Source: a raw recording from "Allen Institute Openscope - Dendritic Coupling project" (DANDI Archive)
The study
Awake, head-fixed mice, free to run, are habituated to Gabor-patch sequences and natural movies whose patterns are violated in later sessions. A dual-beam two-photon mesoscope images two depths of a visual area, to ask whether coupling between apical dendrites and somata depends on how well input matches prediction.

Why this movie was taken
It is one excerpt of many recordings across mice, areas and layers, not chosen for what it shows. Male mouse 656228 (Cux2-CreERT2;Camk2a-tTA;Ai93, 109 days), primary visual cortex; GCaMP6f in layer 2/3 pyramidal neurons brightens as calcium rises. Left: nominal 42 µm, aimed at apical dendrites (may include upper somata); right: 152 µm, aimed at cell bodies. Planes are simultaneous, with separate fixed contrast; bright cells may ghost between panels. 'Flower' forward then reversed 0.8-9.8 s, reversed 10.8-19.8 s; 'Touch of Evil' reversed then forward 20.8-29.8 s; 'worms' forward then reversed 30.8-39.8 s, reversed 40.8-49.8 s; 1 s blanks between. Running is intermittent, 0-12 cm/s (2.5 s means). Recorded at 9.5 Hz, motion-corrected and denoised, 3 raw frames averaged per frame (about 0.31 s), 50.12 s in all. Fast transients are blurred; no scale; orientation may be rotated or mirrored.

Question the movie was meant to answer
Does calcium signal change in either plane during the movies, reversals, blanks or running, and are changes in the two planes related?

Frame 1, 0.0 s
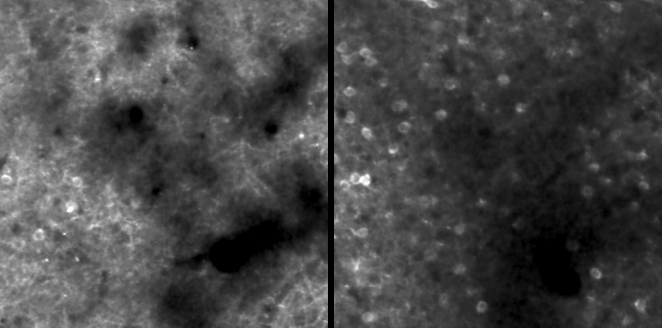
Layer 2/3 pyramidal neurons of primary visual cortex are being sampled at two depths. Their somata sit in the deeper plane, and their apical dendrites branch toward the pial surface, where they meet long-range and feedback axons. Thalamic and local input arrives largely on the basal and perisomatic dendrites. Spikes and dendritic events open calcium channels, and GCaMP6f brightens as it binds the calcium, decaying over several hundred milliseconds. The experiment asks whether apical and somatic signals rise together when forward and reversed movies drive the cells, and whether running, which often raises V1 gain in other studies, alters this.

The first clip has not yet begun, so this frame shows pre-stimulus activity. The shallow plane is a dense mesh of fine processes, with a patch of ring-shaped somata showing that it reaches upper layer 2. The deeper plane holds scattered rings, cytoplasm around nuclei that largely exclude the indicator. A tight cluster of cells is brightest, but one frame cannot separate firing from high expression. Blood vessels, which lack indicator, are dark; the largest probably also shadows the tissue beneath it, so the dim somata there, and perhaps in the close-up, need not be inactive.

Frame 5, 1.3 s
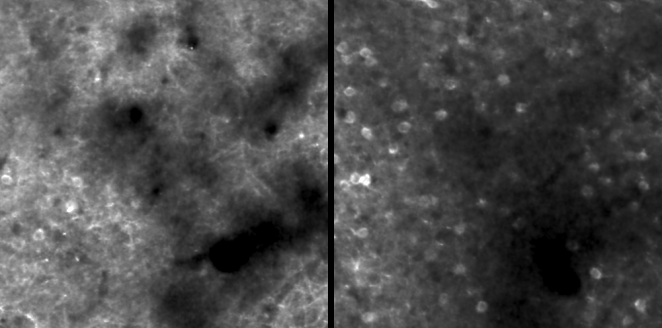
Neuropil calcium rises slightly and together in both planes as the flower clip begins, while the deep somata hold almost steady. In the half second after 0.8 s the diffuse signal between cells gains about 7% above the display's black level at both depths. Neuropil pools many thin dendrites and axons, so a small shared synaptic or dendritic response could show there without strong firing. One onset cannot separate that from a spontaneous or running-related rise.

A thin, curved process at the edge of the shallow plane also flashes, brightening at 0.9 s and peaking at 1.3 s, probably calcium entering a dendrite. No deep soma beneath it flares. The near-silence of the somata fits the sparse firing of layer 2/3 pyramidal cells, which feedforward and lateral inhibition is known to hold near threshold.

The bright deep cluster holds steady for longer than a single GCaMP6f transient usually lasts, which favours high expression or sustained calcium over one recent burst. The planes share a diffuse rise, but that is not yet coupling between one cell's dendrites and its soma.

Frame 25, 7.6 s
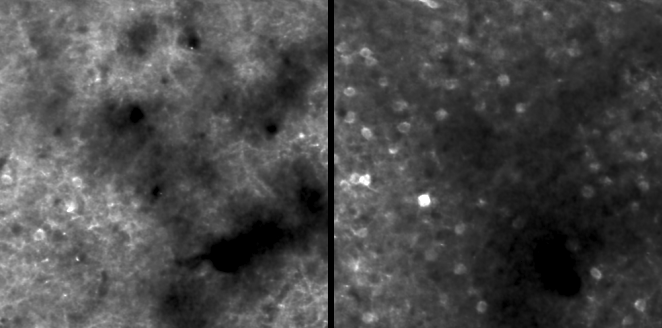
A single layer 2/3 neuron in the deeper plane fires strongly while most of its neighbours stay near baseline. Its soma is a faint ring through 6.0 s, very bright by 6.6 s and still bright at 7.6 s. GCaMP6f from one spike would have largely decayed by then, so a burst or repeated firing is likely. Short processes around the soma also light up at 6.6 to 6.9 s, probably proximal dendrites invaded by spikes. The solid appearance may only be display saturation.

If the clip's halves are equal, the reversal falls near 5.3 s, just before this rise. The cell could be signalling mismatch, or simply preferring a feature in those frames; one event cannot decide. Another deep soma brightens at 3.5 s and fades by 4.4 s, a briefer transient; a process at a distant edge of the shallow plane flashes at 3.8 to 4.1 s.

The shallow plane does light up with the strong bout: at 6.9 and 7.2 s a patch appears at the same lateral position. It has the size of the soma rather than the form of a branch, so optical ghosting from the saturated cell is more likely than tuft calcium. The match in time is therefore not evidence of coupling.

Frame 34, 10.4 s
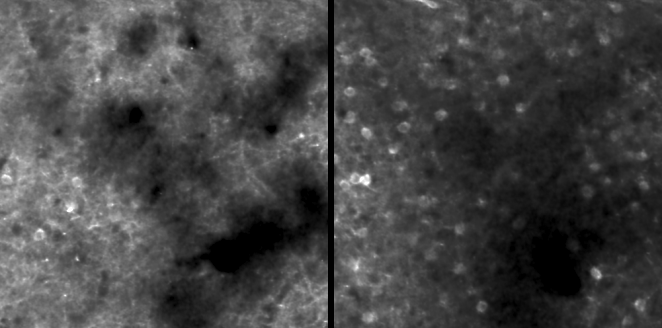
The strongly active deep neuron stops its burst and clears its calcium while the flower clip is still playing. Its soma falls sharply between 7.6 and 8.2 s, fades further by 8.8 s, and is close to its faint baseline by 9.5 s, before the blank at 9.8 s. Losing the stimulus therefore cannot explain the decline. More likely its preferred feature passed, or inhibition or adaptation ended the firing, while membrane and ER pumps removed calcium and GCaMP6f unbound it. With no second rise visible, this looks like one bout of firing lasting a second or two, not a sustained response to reversed playback.

Around the start of the blank, two other deep cells brighten: one from 9.8 s, and a ring-shaped soma beside the large vessel shadow from 10.1 s. They could be offset responses or spontaneous firing. Over the same half second the neuropil sinks by about 5% in both planes, a modest shared fall that loss of visual drive or a quieter brain state could produce. The bright cluster persists into the blank, so its signal does not need the movie, and high expression remains likely. None of this ties one cell's apical dendrites to its soma.

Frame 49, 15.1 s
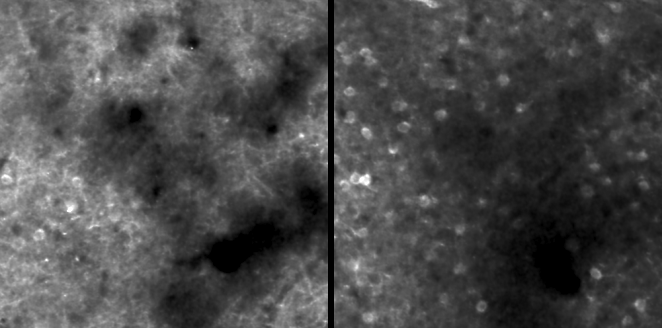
Sparse firing continues as the fully reversed flower clip starts at 10.8 s, with different layer 2/3 neurons taking brief turns. The deep soma beside the large vessel shadow is bright only at 10.1 and 10.4 s and is back to its resting level by 10.7 s, so its calcium rise was a short transient during the blank, either an offset response or spontaneous firing.

An elongated deep structure, probably a thick process beside a faint soma, flares at 12.3 to 12.6 s and is gone by 13.2 s. The neuropil in both planes lifts by several per cent at the same moment, so this flare may belong to a wider rise in activity. The cell that brightened as the earlier blank began lights up again at 14.8 to 15.1 s, and the neuron that fired strongly at 6.6 s rises weakly from 14.5 s. Both are re-activated within flower clips, which favours selectivity for particular movie content, though two passes are few.

In the apical mesh, a tiny spot near a vessel appears only at 13.6 s, possibly local dendritic calcium. No strong deep event goes with it, so it gives no evidence of coupling.

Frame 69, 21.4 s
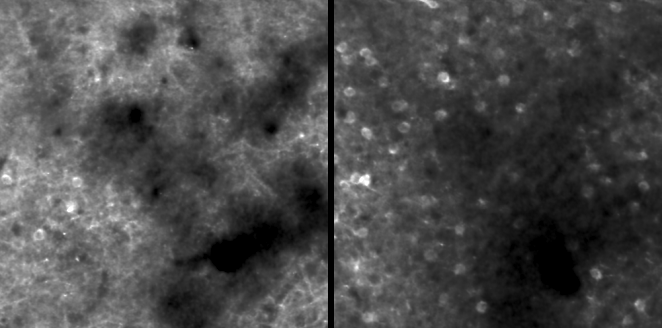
One deep layer 2/3 neuron repeats its strong bout in the reversed flower clip. It is the cell that fired at 6.6 s. After a weak rise near 15 s its soma climbs at 16.4 s, is saturated from 16.7 to 18.3 s and is nearly at baseline by 19.2 s. Both strong bouts begin about 5.6 to 5.8 s after a flower clip starts. If the first clip turned back at its midpoint, the same reversed frames were then on screen, so a reproducible stimulus response is likely. V1 neurons are known to answer natural movies with sparse, well-timed episodes (PMC8397750). The deep soma seen at 3.5 s also fires again, from 17.7 to 18.6 s.

Neuropil in both planes climbs by about 10% between 15 and 20.5 s, as running resumes after near rest. In the following blank two nearby deep neurons are bright at 20.5 s; one began rising by 19.5 s, before the clip ended, so it is not simply an offset response. A soma at the imaging edge flares at 20.8 to 21.1 s.

A soma-sized shallow patch again accompanies the large burst, probably a ghost. At 19.2 s a small shallow spot and a short shallow process brighten alongside a fine deep process. This may be shared dendritic calcium, but one coincidence without a traced connection cannot establish coupling.

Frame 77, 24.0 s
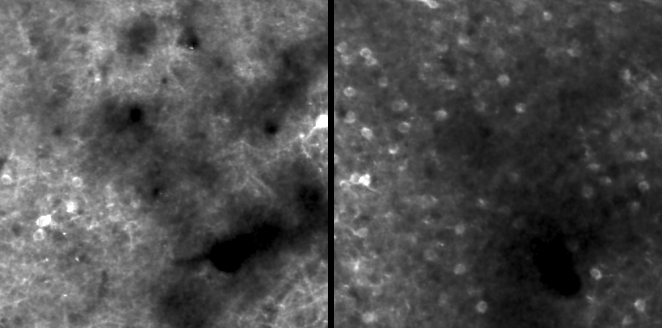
Two upper layer 2 neurons in the shallow plane now fire hard and almost together, the first strong somatic calcium event seen at this depth. Both begin to rise at 23.6 s and look saturated or nearly so by 24.0 s, probably through bursts of spikes. They lie far apart, and the neuropil around them rises too: between 23.0 and 24.0 s the diffuse signal gains about 10% in both planes. The burst therefore rides on a wider rise in activity, which makes shared sensory drive or a brain-state input more plausible than coincidence. If the clip's halves are equal, reversal comes near 25.3 s, so a direction switch is an unlikely cause.

The cell at the imaging edge also lights up branching processes, probably its dendrites, continuous with its saturated soma. Backpropagating spikes could load both compartments, as could dendritic events that help trigger firing; this averaging hides which led. This is soma–dendrite co-activation within one plane. In the deep plane no soma flares comparably, though one brightens weakly in the same frame. The deep neuron still raised at 21.4 s dims at 21.8 s and is faint by 22.4 s as its calcium clears.

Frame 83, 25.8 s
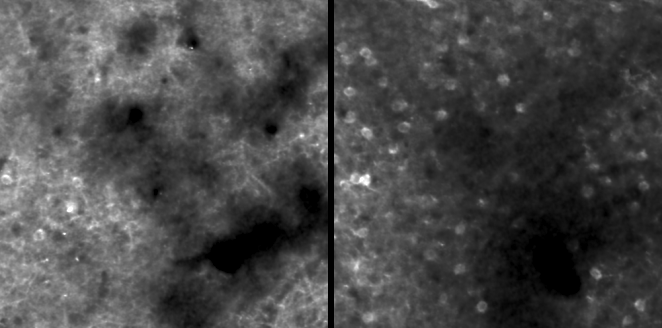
The two upper layer 2 neurons end their burst and clear their calcium almost in step, as they began it. Both somata stay very bright through 24.6 s; the edge cell holds a little longer, and both are close to baseline by 25.5 to 25.8 s. The neuropil in both planes follows the same course, peaking about 11% above its usual level at 24.3 s and returning to it by 25.8 s. The matched rise and fall of two cells and the surrounding neuropil strengthens the case for a common drive, from the movie or a change in brain state. Their decline starts before the probable reversal near 25.3 s, so the switch did not end the firing.

In the edge cell, the branches are already fading at 24.3 to 24.6 s while the soma still looks saturated. Thin dendrites, with more membrane per volume, usually extrude calcium faster, but saturation may hide an equally early somatic decline.

No clear flare follows in either plane in the half second after the likely reversal. No deep soma joins the shallow bursts strongly, so the planes share the diffuse rise rather than paired somatic firing, and this does not show one neuron's tuft coupled to its soma.

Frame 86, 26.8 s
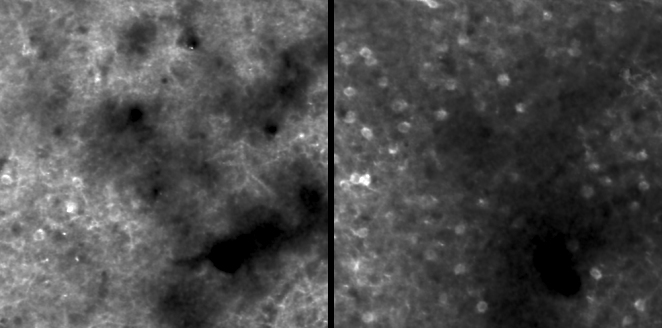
Layer 2/3 somata stay mostly quiet in the 1.5 s after the probable reversal, with no somatic population response to the change in playback direction. The two upper layer 2 neurons that fired together are back near baseline, and their joint bout does not recur here. The neuropil lifts by about 5% in both planes at 26.8 s. That is late for a switch response and smaller than the rise at 24 s, which came before the switch.

The clearest local change is in the apical mesh, where a short branched or ring-like structure beside a fine process brightens at 26.5 s and more at 26.8 s. It is probably a dendritic segment filling with calcium, although a thin slice through an upper soma is possible. Local synaptic input or a backpropagating spike could each produce this.

Among the deep cells, a thin process leaving the persistent bright cluster fades by 26.5 s while its somata stay bright. Its dendritic calcium may be clearing, but a slight focal shift would look similar. A soma beside the vessel shadow is marginally clearer. None of these changes can be traced between planes, so they add no evidence of coupling.

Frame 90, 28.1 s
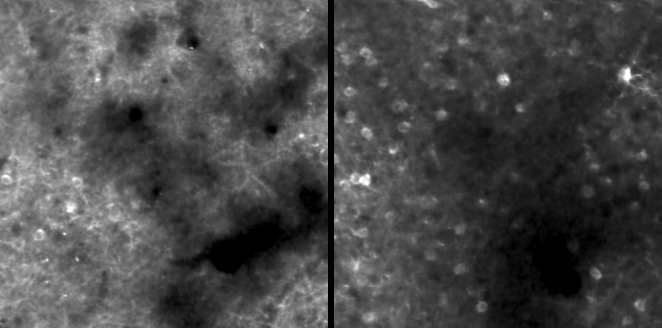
A deep layer 2/3 neuron suddenly fires hard in the probable forward half of the clip, and its calcium rise takes in both soma and dendrites. The soma is dim through 27.4 s, slightly raised at 27.7 s and looks saturated at 28.1 s, so a burst within about 0.3 s is likely. Its branches brighten in the same frame, along with a straighter process, probably its apical trunk, that slants away from the soma until it leaves the plane. Backpropagating spikes would explain this, but dendritic events that help drive the burst could look the same at this averaging.

A second deep neuron, well away, brightens by 27.7 s and a little more at 28.1 s, so it starts earlier. The two may prefer successive features of the movie, and nearly 3 s after the likely reversal neither looks like a direct switch response.

In the apical plane, three short segments brighten at 28.1 s. Two of them lie beyond the point where the deep trunk disappears, along its heading, which is where the ascending dendrite would be expected. They have the form of branches, not of the soma, so tuft calcium is a good reading. A faint soma-sized glow directly above the active cell is more likely a ghost. The gap between planes is not imaged, so coupling is likely but not proven for this event.

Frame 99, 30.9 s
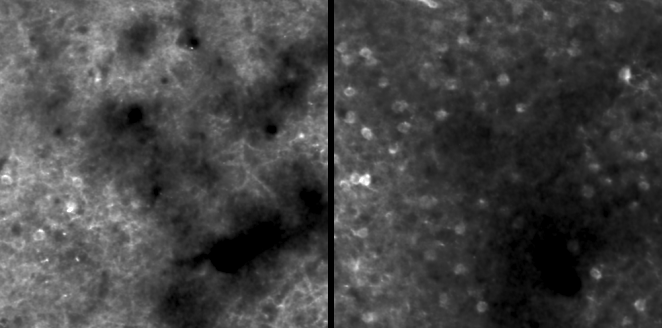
The strongly active deep neuron keeps high calcium for about two and a half seconds, probably through more than one burst, then clears it. Its dendrites peak at 28.4 s, partly fade by 29.0 s and brighten again at 29.3 to 29.6 s, one basal branch as strongly as before. The soma looks saturated through 30.3 s and clearly dims by 30.9 s, so saturation hides any dip between bursts. The second dendritic peak argues against a single burst with branches simply clearing faster than the soma. The soma stays bright into the blank that starts at 29.8 s, but this need not be an offset response. The other deep neuron fades from 28.4 s to near baseline by 29.6 s, a briefer transient.

In the apical plane, the three segments that lit at 28.1 s peak with the deep dendrites at 28.4 s and fade over the next second. They do not return with the second deep peak; instead a thin shallow process nearer the soma's lateral position brightens at 29.3 to 29.6 s. If these belong to the same cell, its tuft branches were recruited differently by successive bursts. The soma-sized glow above the cell stays lit until about 30.3 s, as a ghost should. The brief segments are therefore the best evidence of coupling so far, still without a traced dendrite. The next clip's onset, at 30.8 s, is too recent to judge.

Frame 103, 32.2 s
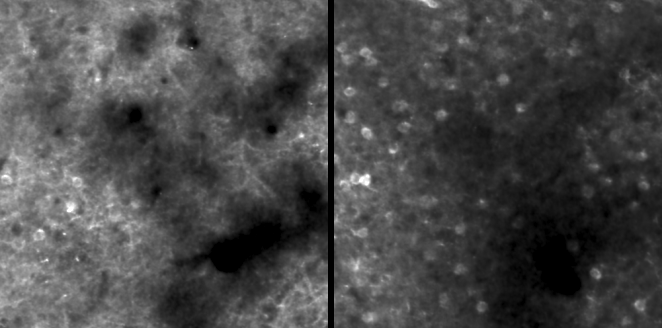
The deep neuron finishes clearing the calcium from its long bout, and the worms clip does not re-excite it. Its soma dims in every frame from 30.9 s and is a faint, partial ring by 32.2 s. A smooth fall over about 1.3 s, with no second rise, is what pumps and GCaMP6f unbinding would produce once strong firing has stopped. The decline was already under way when the clip began at 30.8 s, so clip onset did not end the firing.

The surrounding neuropil changes more than at earlier onsets. It falls in both planes to about 15% below its usual level at 31.2 to 31.5 s, then recovers by 32.2 s. Fine structure stays sharp, so a large focal shift is unlikely, and a shared drop and return in synaptic and dendritic activity is the simplest reading; blood absorption could contribute. The fall follows the onset closely, but the three earlier clip onsets gave a small rise, little change and a slight fall, so it is not a consistent onset response.

No deep soma clearly flares in the first 1.4 s of this fourth clip. The somatic decay has no separate tuft counterpart, so it adds nothing to the coupling seen around 28.4 s.

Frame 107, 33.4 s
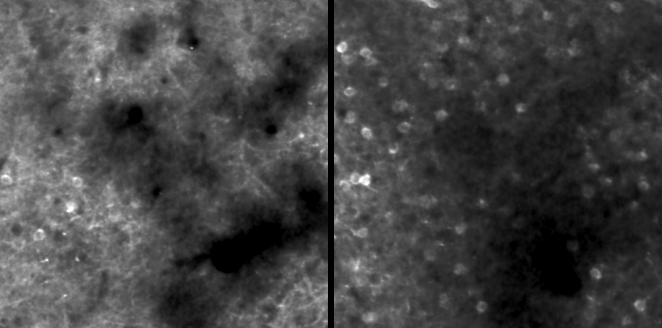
Activity across layer 2/3 surges briefly in both planes about 1.7 s into the worms clip. At 32.5 s the neuropil peaks 7 to 9% above its usual level at both depths, about a quarter higher than one second earlier, and by 33.4 s it is about 10% below. In the same frame several small spots light up in the apical mesh and at least two small deep structures brighten, all largely faded by 32.8 s. So fast and widespread a rise suggests a population burst of synaptic and dendritic calcium. In other V1 recordings neuropil signals are known to be highly coherent across the cortical surface (PMC5519560). Quiet somata change proportionally less than the neuropil around them, which argues mildly against a uniform optical effect.

A deep neuron at the imaging edge, the one that fired at 3.5 s and around 18 s, then fires at 33.4 s while its neighbours stay steady. With the reversal probably not due until about 35.3 s, a preferred feature or spontaneous firing fits better than a direction switch.

The shallow spots near this neuron's lateral position precede its somatic rise by nearly a second and belong to the wider surge, so they are not evidence that its own tuft drove it.

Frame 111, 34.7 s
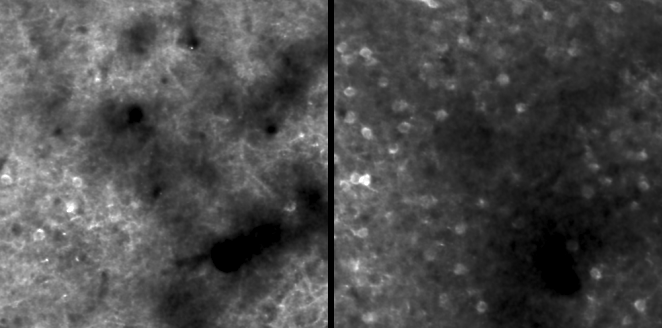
The deep neuron at the imaging edge ends its brief bout and clears its calcium while the worms clip is still playing. Its soma remains bright at 33.7 s, falls sharply by 34.0 s and is a modest ring by 34.7 s. This suggests a short burst, followed by extrusion through calcium pumps and unbinding from GCaMP6f, rather than the prolonged firing seen in some other deep cells. Loss of a preferred feature, inhibition or adaptation could have stopped it.

A different cell begins to respond in the shallow plane: a small ring beside the large vessel, barely visible through 34.4 s, brightens at 34.7 s. The ring shape favours an upper layer 2 soma, with cytoplasmic calcium rising around its nucleus, over a stretch of dendrite. It comes before the probable reversal near 35.3 s, so the switch is an unlikely trigger.

This cell joins a wider recovery: between 33.4 and 34.7 s the neuropil climbs by more than 10% in both planes, probably another swing in shared synaptic and dendritic activity. No deep soma clearly rises with the shallow ring, so the planes again share a diffuse change without paired somatic firing.

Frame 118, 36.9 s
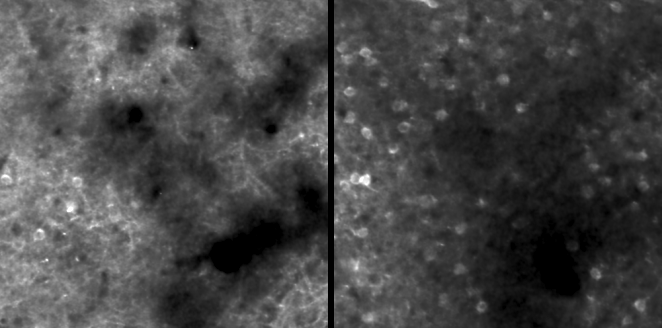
The small upper layer 2 neuron beside the large vessel ends a brief bout and clears its calcium around the probable reversal of the worms clip. Its ring is brightest at 35.0 to 35.3 s and has almost vanished by about 36 s. A short burst, followed by calcium extrusion and GCaMP6f unbinding, would explain this. The decline overlaps the likely switch near 35.3 s, but this cell began firing before it, so the overlap need not be causal.

The neuropil swings with it in both planes: high at 35.0 to 35.3 s, lower at 35.6 s, high again at 36.2 s and falling by 36.9 s. Since the first peak precedes the probable switch and the swings resemble those earlier in the clip, they read as ongoing shared fluctuation rather than a reversal response. The deep somata hold nearly steady, and the two upper layer 2 neurons that fired together at 24 s stay quiet.

One tiny spot in the apical mesh, near a round vessel, brightens by 36.3 s and is already weaker at 36.9 s, probably calcium entering a spine or thin dendritic segment. No deep soma flares with it, so the spot looks like local dendritic activity and gives no evidence of coupling.

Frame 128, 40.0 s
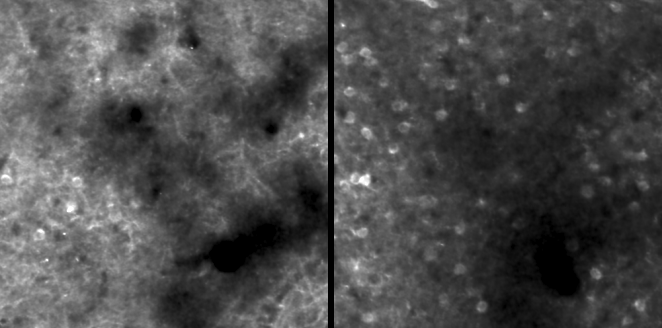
Layer 2/3 somata stay sparse through the end of the worms clip, with one deep neuron probably firing a short burst while its neighbours hold steady. Its soma, below the persistent bright cluster, is a modest ring through 38.5 s, brighter at 39.1 and 39.4 s, and close to its starting level by 40.0 s as pumps clear the calcium. The same cell was briefly bright at 2.2 s, in another clip. The rise comes nearly 4 s after the probable reversal and before the blank at 39.8 s, so a preferred late feature or spontaneous firing fits better than a switch or offset response.

In the apical mesh, one tiny spot brightens only at 39.4 s, probably calcium in a spine or thin dendrite. It overlaps the deep burst in time but lies laterally far from that soma, so it is weak evidence of coupling.

As the blank begins, the neuropil rises by about 10% in both planes between 39.4 and 40.0 s, after having sunk about 10% below its usual level near 37.5 s. A small deep spot, probably a process, flashes at 40.0 s. A change in visual drive or in brain state could produce this shared rise; it began by 39.7 s, so the blank alone may not explain it.

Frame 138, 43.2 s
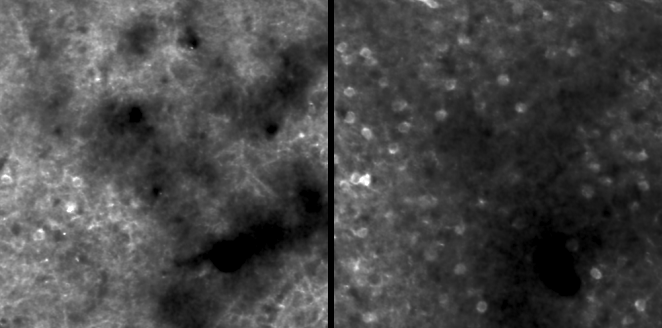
The strongest shared rise so far peaks in the blank, and the fully reversed worms clip that starts at 40.8 s does not prolong it. Neuropil in both planes is 10 to 14% above its usual level at 40.3 to 41.0 s and settles back by about 41.9 s. The rise precedes the clip, so clip onset cannot have caused it. The interval from 40.0 to 42.5 s also holds the fastest mean running of the excerpt, about 12 cm/s, so an arousal-linked increase is plausible, but one coincidence with coarse speed bins cannot show it.

No resting deep soma flares strongly and no upper layer 2 neuron bursts through the first 2.4 s of playback. Smaller structures do change: a tiny deep spot is brightest at 40.3 s and has faded by 41.0 s, and two short shallow processes light up at 41.0 to 41.9 s, probably calcium in thin dendrites. The persistent deep cluster is slightly stronger around 40.3 to 41.3 s, which suggests some calcium fluctuation on top of probable high expression.

By 43.2 s the neuropil in both planes is a few per cent below its usual level. The two depths again move together, but as a diffuse change that does not identify one cell's dendrites and soma.

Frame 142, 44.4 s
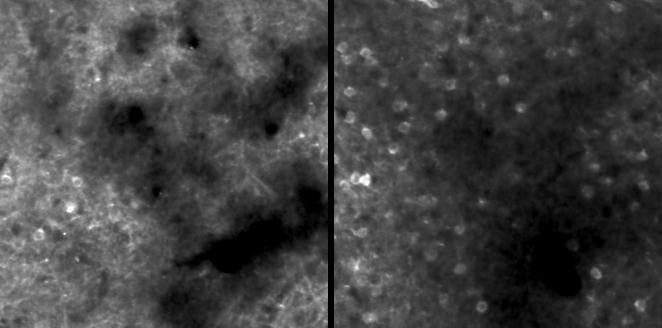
Layer 2/3 somata remain mostly quiet 2.4 to 3.6 s into the fully reversed worms clip. No deep soma flares strongly; the edge neuron that fired earlier brightens only weakly, at about 43.5 s. No upper layer 2 neuron fires visibly. The persistent deep cluster stays bright and steady, as high expression would predict.

What does change is shared. The neuropil sinks in both planes from 43.2 s, most steeply at 44.4 s, when it is about 12% below its usual level. The same depth of dimming, with similarly broad dark zones around the vessels, occurred at 31.2 to 31.5 s and reversed within a second, so this looks like another trough in an ongoing fluctuation rather than a lasting shift of focus.

A fall in shared synaptic and dendritic activity would explain it. Vessel dilation remains an alternative contribution: extra blood absorbs light and dims the tissue beneath, and two-photon signals are known to carry such occlusion effects (PMC12119086). A dim margin also looks broader whenever the tissue around it darkens. Either way, dimming in both planes is not evidence of apical–somatic coupling.

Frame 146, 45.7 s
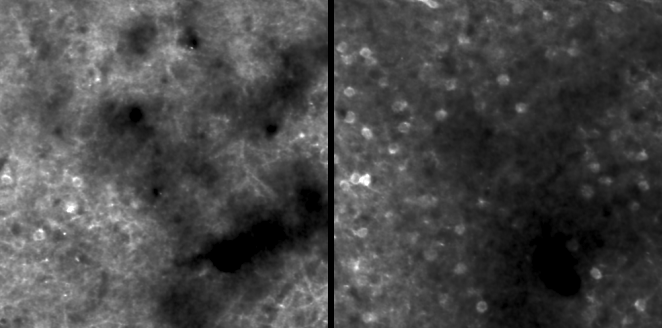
The neuropil recovers in both planes while layer 2/3 somata stay quiet through the middle of the fully reversed worms clip. The diffuse signal is still about 12% low at 44.8 s and is nearly back to its usual level by 45.7 s. No deep soma flares in this interval, and the upper layer 2 somata keep their rings without a visible burst. The small bright spots in the apical mesh also persist throughout, so they are more likely steady, indicator-rich processes than brief dendritic calcium events.

This clip has no direction switch at its midpoint, near 45.3 s, yet the shared rise falls right there. Without knowing that, it could have been taken for a reversal signal. At the probable switches near 5.3, 25.3 and 35.3 s no consistent rise was seen, so these diffuse swings do not track playback direction.

A recovery within about a second suits fluctuating neuropil activity, though blood vessels relaxing after dilation could add to it. With no distinct somatic or branch-shaped transient in either plane, this interval does not test apical–somatic coupling.

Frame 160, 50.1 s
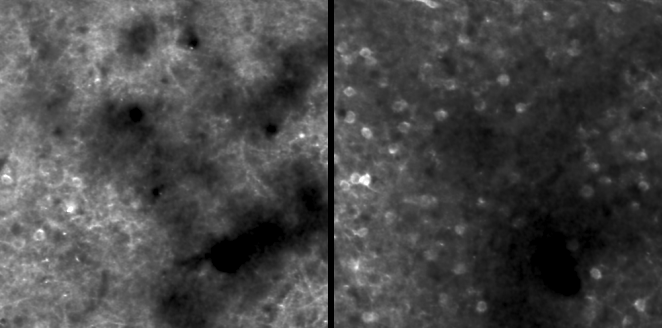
Layer 2/3 ends the recording without a strong firing bout, but several deep cells brighten weakly at 46.6 to 47.3 s. They include the edge neuron active earlier and the soma beside the vessel shadow, while the neuropil rises only slightly. No upper layer 2 neuron repeats its burst. The persistent deep cluster stays bright into the final blank at 49.8 s, still favouring high expression over stimulus-driven firing.

The tissue probably drifts slightly in depth. By 50.1 s one upper layer 2 ring weakens and fine apical branches fade, while faint rings and processes elsewhere in the deep plane become clearer. Such mixed changes suit different slices through the same cells better than a shared calcium change. The process beside the persistent cluster is visible again without a somatic flare, so its fading at 26.5 s was more likely focal than calcium clearance.

The final blank is too short to judge. Overall, somatic firing is sparse and staggered, with no consistent response to onsets, reversals or blanks, while the neuropil of both planes rises and falls together throughout. Coupling within one cell is best supported at 28.1 to 28.7 s. Running speeds averaged over 2.5 s show at most a weak relation to the neuropil level.

